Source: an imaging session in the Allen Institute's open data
# A motor cortex neuron that earned water with little sign of being steered

For half an hour, one neuron in the motor cortex of a mouse controlled her water supply. Whenever the cell became active during a trial, a motor moved a drinking port towards her mouth. Mice usually learn within minutes to drive such a cell harder. This mouse collected 82 rewards, yet apart from a four-minute surge at the start, the neuron behaved much as it had before the task. On a rough estimate, its resting activity would have earned about as large a share of the rewards.

The rest of the circuit was far from indifferent. Many nearby cells brightened as the port approached, peaked at the first taste and fell quiet during drinking. But these responses, like the mouse's larger movements, came after the neuron had set the port going. This patch of cortex closely followed the consequences of one cell's activity, with little sign that it controlled that activity.

## The circuit and the task

Layer 2/3 of primary motor cortex is a network of excitatory and inhibitory neurons. It receives input from sensory cortex, frontal cortex and thalamus, and feeds the deeper layers that send commands to the brainstem and spinal cord. A brain-computer interface lets an experimenter choose one of its cells, the conditioned neuron, and make reward depend on that cell alone. Across ten mice in this task, Daie and colleagues (bioRxiv, 2026) found that the conditioned neuron's response roughly doubled within 40 trials and success rose, while most surrounding cells changed little. They chose cells that were very active but responded weakly to the start of a trial, and this one was probably chosen likewise.

Here the mouse was a head-fixed, seven-month-old female whose excitatory neurons made the calcium indicator GCaMP6s, which brightens when a cell fires and fades over seconds. Twenty-three hand-picked cells were followed about 125 micrometres below the surface, in a field 0.7 millimetres wide: the conditioned neuron and 22 others, here called its neighbours. They were recorded for three minutes at rest and then for 145 trials. The mouse's previous training is not recorded.

Each trial began with the port withdrawing and a tone. Whenever the neuron was brighter than its median resting level, the port stepped closer, with a delay of about half a second. The brighter the cell, the faster the steps. Nine steps within ten seconds brought the port into position, and a lick released water. After a reward, the next trial began about two seconds after the neuron had dipped below the threshold. The rules stayed the same throughout, although the port failed to follow the neuron on the first trial.

Brightness is given as a percentage above each cell's quiet level, and changes as percentage points. A burst is a rise of at least about 80 points within a second, and presumably reflects a volley of spikes. All measurements come from this one session in one mouse.

## The conditioned neuron kept its resting habits

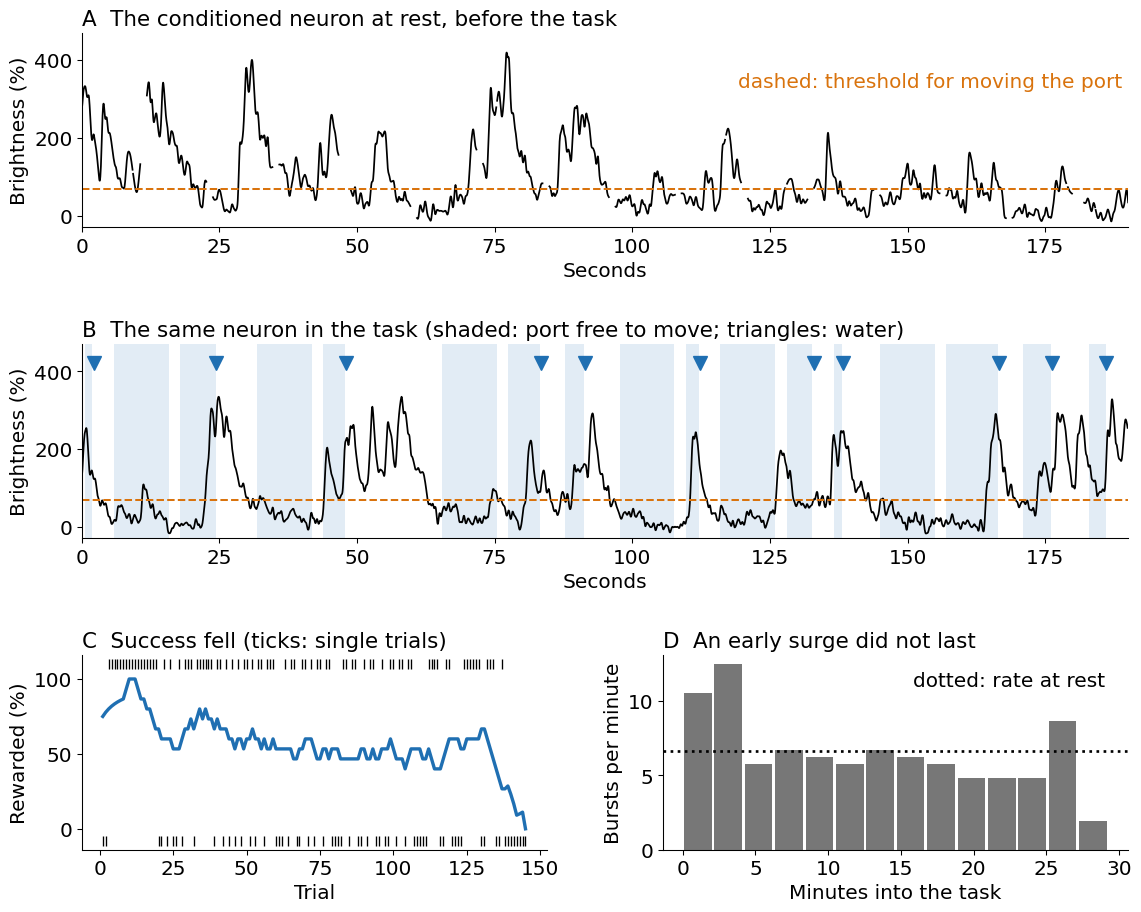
The neuron was already very active before any water depended on it (panel A). It produced 6.6 bursts per minute at rest and 6.5 per minute in the task. The typical burst added about 140 points. Bursts came irregularly, often in clusters, with a median gap of six seconds and occasional lulls of up to a minute. The cell's mean brightness in the task was 94% of its resting value, and that of the median neighbour was 95%.

The mouse won 82 of 145 trials, or 57%. The neuron's summed activity above threshold accounted for 143 of the 144 outcomes after the first trial, so it is possible to ask what other activity would have earned. The same activity, slid in time so that it bore no relation to the trials, would have won 54 to 60%. The resting activity would have won 62 to 65%. That is only a rough estimate, because the lively first half of the rest period would have won nearly 90% and the quiet second half about 35%.

The explanation is probably simple. Roughly one burst was enough to deliver the port, and a cell that bursts irregularly six times a minute will do so in a little over half of all ten-second windows. A respectable success rate therefore needed no control over the cell at all.

## An early surge did not last

The exception came at the beginning (panels C and D). From the third trial to the nineteenth, the mouse won 17 times in a row, a streak that arises in about 2 of 1,000 random orderings of her results. During those four minutes the neuron burst 12.1 times per minute. Afterwards it burst 5.6 times per minute, and she won 52% of trials, losing the last eight.

The surge was not a general excitement of the circuit. The conditioned neuron was 0.72 standard deviations more active than it was later, while the median neighbour showed no difference. But swings of this size were not peculiar to it: in their own best four minutes, two neighbours rose by about 0.7 and 0.9. Nor were the extra bursts confined to moments when they helped. Their rate was raised both while the port could move (10.2 against 4.5 per minute) and after it had arrived (13.1 against 7.9).

Fading fluorescence is unlikely to explain the end of the surge, because the bursts became rarer without becoming smaller. It may explain some of the late failures. The neuron's dimmest level sank by about a fifth over the session, against about 5% for the neighbours, and allowing for this could lift later success to about 60%. Thirst probably waned too, since bouts of licking shortened from 2.8 to 1.9 seconds between the first and last 20 rewards. Yet the mouse collected every reward, a median of 0.14 seconds after the port arrived, and was no slower at the end.

The surge could be rapid learning that was then lost. Daie and colleagues measured learning over the first 40 trials only, and this mouse won 75% of those. It could also be a response to the session's first water, or one of the cell's own slow swings, since it was just as bright during the first half of the rest period. A single episode cannot separate these.

## The larger movements and the neighbours followed the port

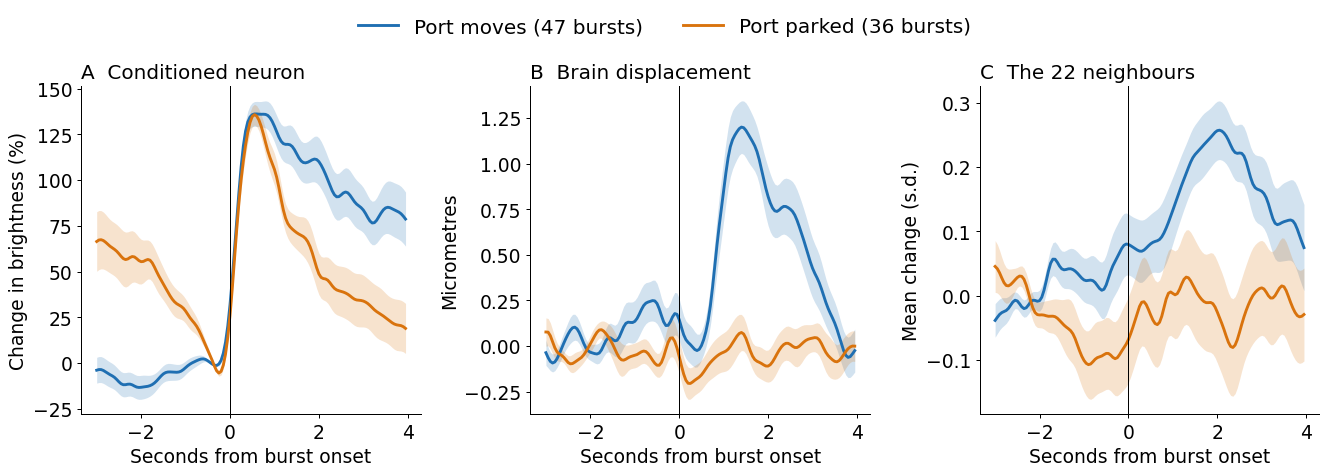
An easy way to control a motor cortex neuron would be to make whatever movement activates it. At first sight this mouse did so: in the two seconds before each reward her brain shifted by about a micrometre, an indirect sign of body movement, and many cells brightened. Most of this, however, came too late to be the cause.

The neuron made bursts of nearly identical size in two situations. In 47 cases the port was free and advanced several steps, the first about 0.6 seconds after the burst began. In 36 cases the port was already parked at the mouth, at least 2.5 seconds after a reward. (Shading in the figures shows standard errors.) When the port moved, the brain shifted by 1.0 micrometre between 1 and 2.5 seconds after burst onset, and the neighbours rose by an average of 0.22 standard deviations. Both changes were as large when the mouse had not yet licked. When the port was parked, both were essentially zero. The difference between situations was clear for displacement (p < 0.001) and for the neighbours (p < 0.01), although the parked bursts came after drinking, in a cell still bright from earlier firing.

Even a single isolated step of the port was followed by a shift of 0.8 micrometres. This peaked about 0.3 seconds later, long after the 0.04-second step had ended, which suggests a reaction by the animal more than a vibration. She evidently tracked the port, since on 65% of rewarded trials her tongue touched it before it had fully arrived. In the published task the whiskers sense a pole on the port. The likely chain runs from neuron to port, from port to whiskers and ears, and from there to the body and back into motor cortex.

Smaller movements did come first. The brain shifted by about 0.2 micrometres just before the bursts that moved the port, and by a similar amount as bursts began at rest (p about 0.02). The neighbours also rose with those twenty or so resting bursts, by 0.17 standard deviations. The conditioned neuron may therefore share some movement-related input with them. That link preceded the task, but the mouse could have exploited it with paw or whisker movements that barely disturb the brain.

In the task the neighbours gave no warning of a burst. When the conditioned neuron was quiet, their combined activity predicted its next burst no better than a coin toss (a score of 0.50, with chance spanning 0.43 to 0.57). Whatever triggered the bursts may lie among the many cells that were not followed.

## Water often drew an extra burst from the neuron that had earned it

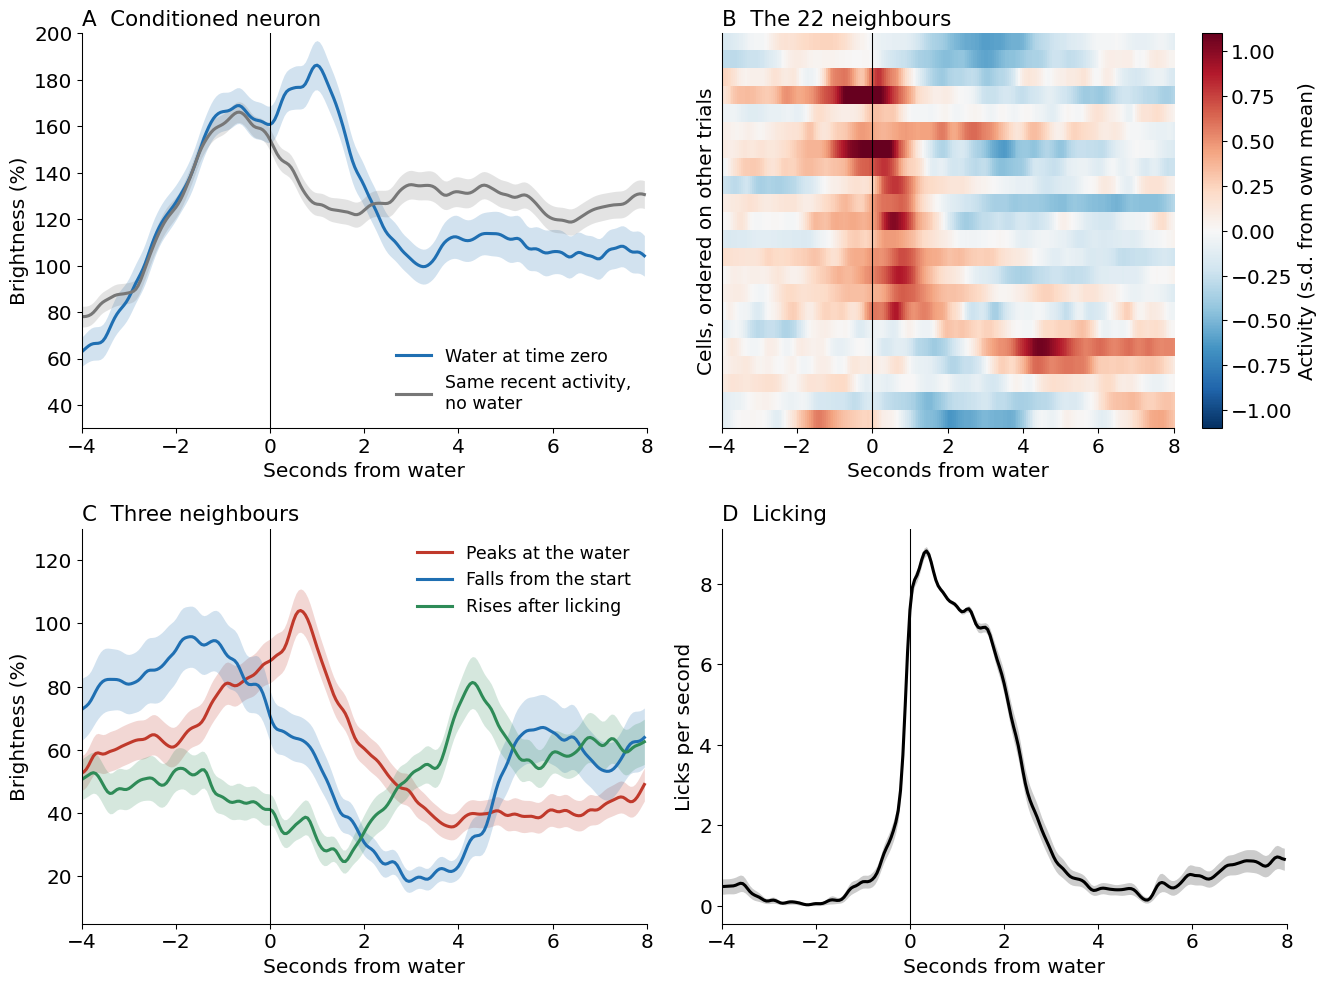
The conditioned neuron had to be active before a reward, so its rise up to that moment says nothing. What it did next was not forced by the rules. It rose to a second peak one second after the water (panel A). A fresh burst began within that second on 29% of rewards, against 9% at moments with the same recent activity but no water. On average the cell was 40 to 50 points brighter than its recent history predicted (p < 0.001). It then paused: only 6% of rewards were followed by a burst between 1 and 2.5 seconds later, against 22% of the comparison moments.

Eight of the 22 neighbours also stepped up just after the water. The conditioned neuron therefore probably shares an input that signals reward, tongue contact or the start of licking, three things that coincide here. Reward responses in motor cortex are known from other work (Lee and colleagues, eLife, 2022).

Late activity had a cost. About 70% of the neuron's above-threshold signal came between the port's arrival and the next trial, a period that made up 35% of the session. When the cell burst again after a reward, as it did 44 times, the next trial was a median of 7.8 seconds away, and once 25 seconds. Otherwise the wait was 4.1 seconds. The resting activity would have wasted a similar share (78%) under the same rules. This is what follows when clustered bursts and a slow indicator meet a goal that is reached quickly.

## The neighbours peaked at the water and fell quiet during drinking

The largest shared event in the circuit was a rise and fall around each reward (panels B to D). Thirteen of the 22 neighbours brightened as the port approached. Their overall average peaked half a second after the water and then dropped, while the mouse was licking about seven times a second, to a trough at 3.4 seconds. The drop occurred on 78 of 82 rewards. Sixteen cells fell reliably from their level just after the water, and ten went below their session average. One of these sank from 77% before the approach to 21% at the trough.

A few cells ran against the tide. Three stayed above their average as the drink ended. Two rose after licking stopped, by 42 and 20 points, and still rose, a little less, when no new trial began in the next three seconds. Different cells thus peaked at different stages of a reward. Each cell's pattern was largely the same in the first and second halves of the rewards (median correlation 0.78), and the approach response did not grow with practice.

Brain movement and the glow of surrounding nerve fibres can both imitate such signals. The drop was the sturdier result, surviving in 14 cells after allowing for movement and in 10 after allowing for shared background. The approach response survived in only four and three cells respectively. Much of it is therefore a diffuse, movement-linked signal that cannot be assigned to single neurons. The dip below average remained in five to ten cells, depending on how movement was allowed for.

This task is normally run in the forelimb region of motor cortex. A plausible mechanism is that the mouse stirs as the port approaches and holds her body still to drink, which withdraws movement-related input from these cells. Local inhibition recruited by reward could also contribute. Licking itself does not seem to set the timing, because the trough came at 3.3 to 3.5 seconds whether bouts typically lasted two seconds or three. That fits firing that stops soon after the water, followed by the slow fading of the indicator.

## The start of a trial reached the circuit but did not trigger bursts

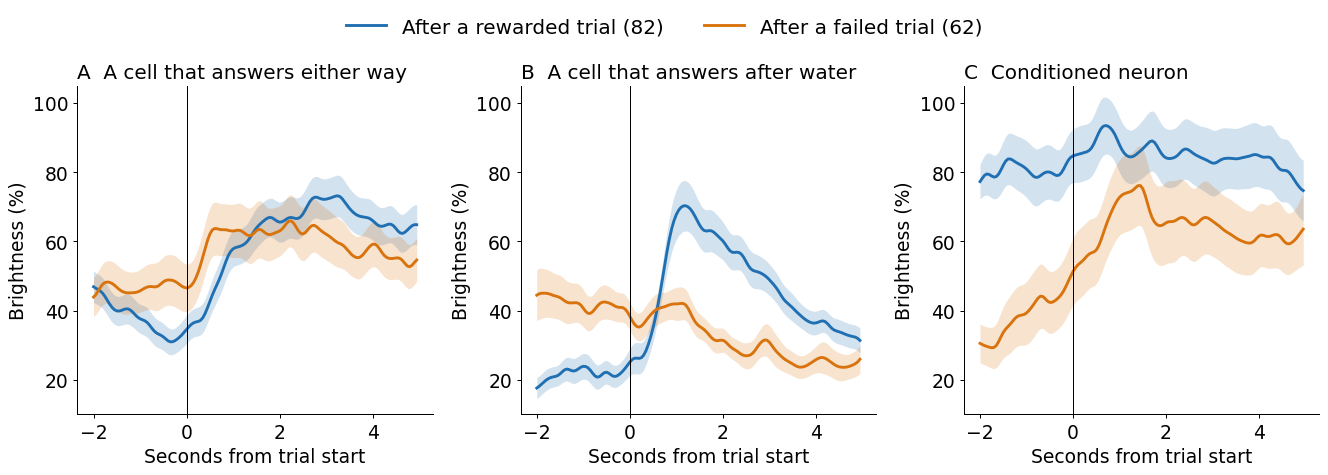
Eight of the 22 neighbours brightened within about a second of the tone and the port's withdrawal (panel A shows one). The mouse also flinched then, and only three or four cells still responded after allowing for movement or shared background. News of a new trial did reach this cortex, but the conditioned neuron made little use of it (panel C). It rose by 16 points, about an eighth of a burst, and part of that was recovery from the lull that had caused a preceding failure. It began 28 bursts in the two seconds after trial starts, against 32 in the two seconds before.

One neighbour answered in a strikingly conditional way (panel B). After a rewarded trial it rose by 38 points, peaking at 1.2 seconds. After a failed trial, with the same tone, it did not rise at all on average (p < 0.001 for the difference). The response was similar in both halves of the session, and was still 31 points when the water lay more than seven seconds in the past. The cell was among those quietened by drinking, so it started from a lower level. A difference of 22 points remained after allowing for this and for the mouse's larger flinch after rewards.

This resembles a memory of the last outcome, but there is a plainer candidate. Only after a success does the port withdraw all the way from the mouth. The cell may signal that departure, or the change of posture that ends a drink. It stayed unresponsive after 11 failures in which the port had come more than halfway, so withdrawal over a moderate distance was not enough.

## Rest and task shared a loose pattern of partnerships

The cells were largely independent of one another. The average pair had a correlation of 0.05 at rest and 0.07 in the task. Pairs that fluctuated together at rest tended to do so in the task as well: across all 253 pairs the two patterns correlated at 0.34, where chance seldom exceeded 0.16. That is at the low end of the agreement between equally short stretches of the task and the remainder of it (0.28 to 0.70). The resemblance roughly halved without the signal common to all cells. Standing connections or shared inputs probably supply a weak scaffold on which the task's events act.

The conditioned neuron had no strong team among these cells. Its median correlation with a neighbour was 0.04 at rest and 0.08 in the task. Its best task partner reached 0.32, up from 0.04 at rest. That pair stayed near or above 0.3 for most of the task, but fell to its resting value in about one three-minute stretch in ten. The two cells may have gained a common drive, although so short a rest cannot establish it.

## What the session suggests

Daie and colleagues propose that learning in this task reroutes activity present before a trial towards the cells that drive the conditioned neuron. In this session there was a lively target cell, a few neighbours that registered the start of a trial, and an animal that reacted to the port's steps. Yet the neuron's bursts did not become lastingly more frequent, or better timed to the trials than chance.

The reason is a guess. The cell's ordinary activity already paid on about half of the trials, and extra activity after a reward postponed the next one, so there may have been little to gain. What the session does show is that frequent rewards, movement before each reward and a task-locked population can all follow from one cell bursting at about its resting rate. None of them alone demonstrates that an animal has taken control of it.

